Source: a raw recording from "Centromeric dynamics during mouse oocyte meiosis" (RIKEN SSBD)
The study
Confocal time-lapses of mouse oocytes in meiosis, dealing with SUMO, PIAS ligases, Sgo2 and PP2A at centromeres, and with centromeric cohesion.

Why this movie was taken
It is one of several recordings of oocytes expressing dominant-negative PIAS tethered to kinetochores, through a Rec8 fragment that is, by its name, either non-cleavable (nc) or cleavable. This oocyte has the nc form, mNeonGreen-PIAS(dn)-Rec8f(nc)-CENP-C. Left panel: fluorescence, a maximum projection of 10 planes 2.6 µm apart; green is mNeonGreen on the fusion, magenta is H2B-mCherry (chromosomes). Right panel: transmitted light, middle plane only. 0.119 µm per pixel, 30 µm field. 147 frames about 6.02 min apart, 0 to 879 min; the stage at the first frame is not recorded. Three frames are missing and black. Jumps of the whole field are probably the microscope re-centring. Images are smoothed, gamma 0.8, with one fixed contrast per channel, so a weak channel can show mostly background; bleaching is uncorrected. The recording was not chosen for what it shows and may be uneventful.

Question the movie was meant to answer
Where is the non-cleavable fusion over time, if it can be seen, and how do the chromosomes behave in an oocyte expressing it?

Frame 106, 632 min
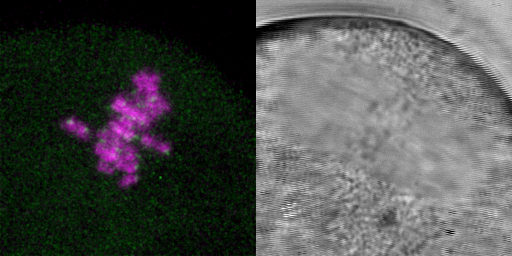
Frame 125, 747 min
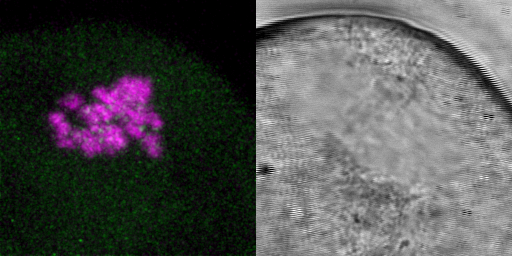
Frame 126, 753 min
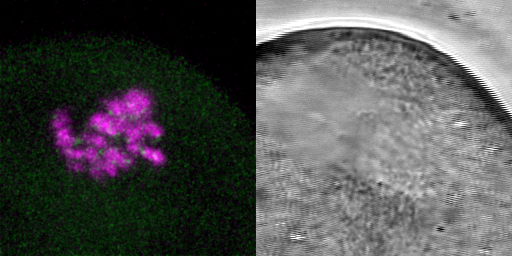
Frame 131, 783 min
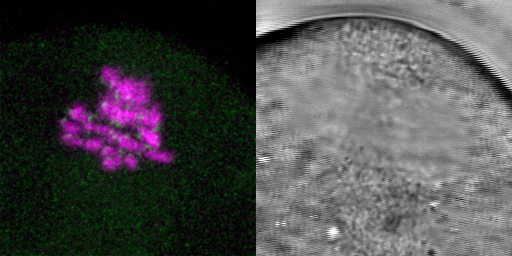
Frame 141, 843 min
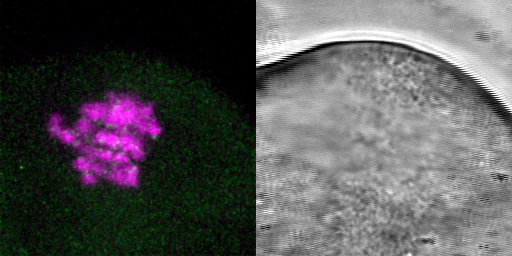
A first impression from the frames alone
The meiosis II band forms first and is lost about two hours later, which looks like delayed loss of cohesion. Frames: the chromosomes make a fairly narrow band from about 524 to 626 min, with only a few strays. From about 650 min they spread along the spindle axis into a broad set that never narrows again, while streaked, granule-free cytoplasm persists. Known: a plate needs sister kinetochores that pull against each other, and single chromatids cannot biorient stably. Inference: if all sister cohesion had been destroyed at anaphase I, even a temporary band would be hard to explain. The delay suggests that weakened centromeric cohesion fails chromosome by chromosome under spindle pull during the metaphase II arrest. Intact dyads with decaying attachments, or a spindle turning toward the viewer, could also widen the band.

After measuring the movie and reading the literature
A chromosome band forms, then suddenly widens
In one mouse egg of four with a SUMO-blocking protein held at its centromeres, the chromosomes formed a loose band for about an hour and a half and then spread along the spindle within about 12 minutes; up to three chromatid-sized pieces at a time were already visible before the band, so the sequence is not good evidence that sister chromatids came apart late, and a turn of the spindle may explain part of it.

The tests that would decide this, centromere counts in spreads and 3D width, cannot be run on these files. What can be said is narrower.

After the first polar body forms, the chromosomes left in this oocyte scatter, gather and spread again. Along the spindle axis seen in transmitted light, the central 80% of chromosome signal spans 4.8 µm (range 4.1-5.8) at about 548-632 min and 7.1 µm (6.0-10.1) from 644 min on. The step takes about 12 min, holds for fixed axes from 5° to 35° and is not a loss of focus. With strays removed, the main mass still widens, 4.6 to 6.7 µm, but the ranges overlap. The band was never a good plate: 4.6 µm at its narrowest, against 3.5-3.9 µm in the one testable cleavable oocyte, which keeps its plate.

The proposed cause, cohesion failing during the metaphase II arrest, does not follow. Before the band, 11 of 19 sightings of isolated objects carry no more than 2.3% of the chromosome signal, about the smallest a dyad should carry; in the cleavable oocyte 0 of 11 do, and two other thresholds give the same contrast. The limits matter. At most three such objects are seen at once, most are dim, and keeping only bright ones leaves 2 of 9. So a few single chromatids before the band are likely, not proven, and most chromosomes may still be paired. After the widening, isolated objects are larger, not smaller (median 5.4%), which late separation would not predict.

The sequence repeats in 0 of 3 other non-cleavable oocytes: L18 stays broad, while L14 and L27 narrow with time. L14 narrows while small pieces remain around the band, so a fairly narrow band is poor proof of intact cohesion. Published work agrees: with partly degraded Rec8, most single chromatids stay near the equator and many strays return (PMC9858517).

The projection could have produced part of the step. The granule-free zone shortens from 20.6 to 16.5 µm exactly when the set widens, and the set narrows across the axis. A tilt near 37° would give about 6.4 of the 7.1 µm. Chromosomes lying out on both sides at frames 106-112 argue against tilt alone; width does not track zone length within either phase, but that test is weak.

The source paper appears to be Ding et al. 2018, identified by recall and a citation and not readable here. As cited, PIAS and SUMO maintain pericentromeric cohesion after anaphase I. Early, partial loss followed by loose alignment fits best, at about even odds. What is left is one oocyte's time course, of unknown cause.

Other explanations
1. Apparent widening mostly from spindle tilt or a change in the imaged section (about 30% as main cause). For: the clear zone shortens at frame 107, implying about 37° of tilt if the spindle length is constant; a simple disc model (4.7 µm thick, 8.6 µm wide) then gives about 6.4 of the observed 7.1 µm (inference). The set also narrows across the axis. Against: separate chromosomes lie out on both sides at frames 106-112 (width 10.1 µm at frame 112); within either phase, width does not follow clear-zone length (rho -0.24, p 0.40; rho -0.15, p 0.35), a weak test. Only a z-stack settles it.
2. Delayed loss of cohesion under spindle pull, the first reader's reading (about 10%). For: abrupt widening after a narrower phase. Against: small objects precede the band; isolated objects are larger afterwards (frames 107-124: median 5.4%, 9 of 14 above 4%); 0 of 3 other oocytes repeat it. The first two points are weakened by dimness and by merging of objects.
3. Mostly intact dyads whose attachments fail late (about 7%). For: 5-7% objects, one with two green foci at frame 106; few small bright objects. Against: early small objects, absent at the same stage in L33.
4. Display, bleaching or focus artefact (about 3%): sharpness unchanged, signal rises rather than fades.

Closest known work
Nearest opened: PMC9858517 (passages): metaphase II mouse eggs with partly degraded Rec8; chromatids separate gradually, most stay near the equator, about 62% of misaligned chromatids return within 3 h. Same: loose, reversible alignment with reduced cohesion. Differs: Rec8 removed during metaphase II, 3D tracking, no PIAS. Left as new: only this one oocyte's abrupt 2D widening, of unknown cause.
Ding et al. 2018 (no PMC id, not opened; cited in PMC12436617): probably these recordings; PIAS/SUMO needed to keep cohesion after anaphase I.
PMC12436617 (passages): single sister chromatids when separase stays active from meiosis I to II; different perturbation.
PMC12618256 (passages): REC8 degradation in mouse oocytes; separation increases over time, and degradation in meiosis I shows as single chromatids at metaphase II.
PMC8629431 (passages): live conversion to single chromatids after meiosis I when centromeric Rec8 is cleaved.
PMC3149067 (abstract only): scattering of chromatids after long mitotic metaphase; like the first reader's idea, but in mitosis.

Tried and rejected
Minimum-axis width from second moments shows the same step, but its axis swings once the set is round, so the transmitted-light axis was used. The tensor axis is unreliable in L33, so only minimum-axis width is used there. Peak counts saturate near 12-24 and cannot distinguish 20 dyads from 40 chromatids. Green foci are too dim in meiosis II to count sister pairs. Defocus and choice of axis were tested and do not explain the step. An earlier draft said "some or many" chromosomes had separated; the brightness filter does not support "many".

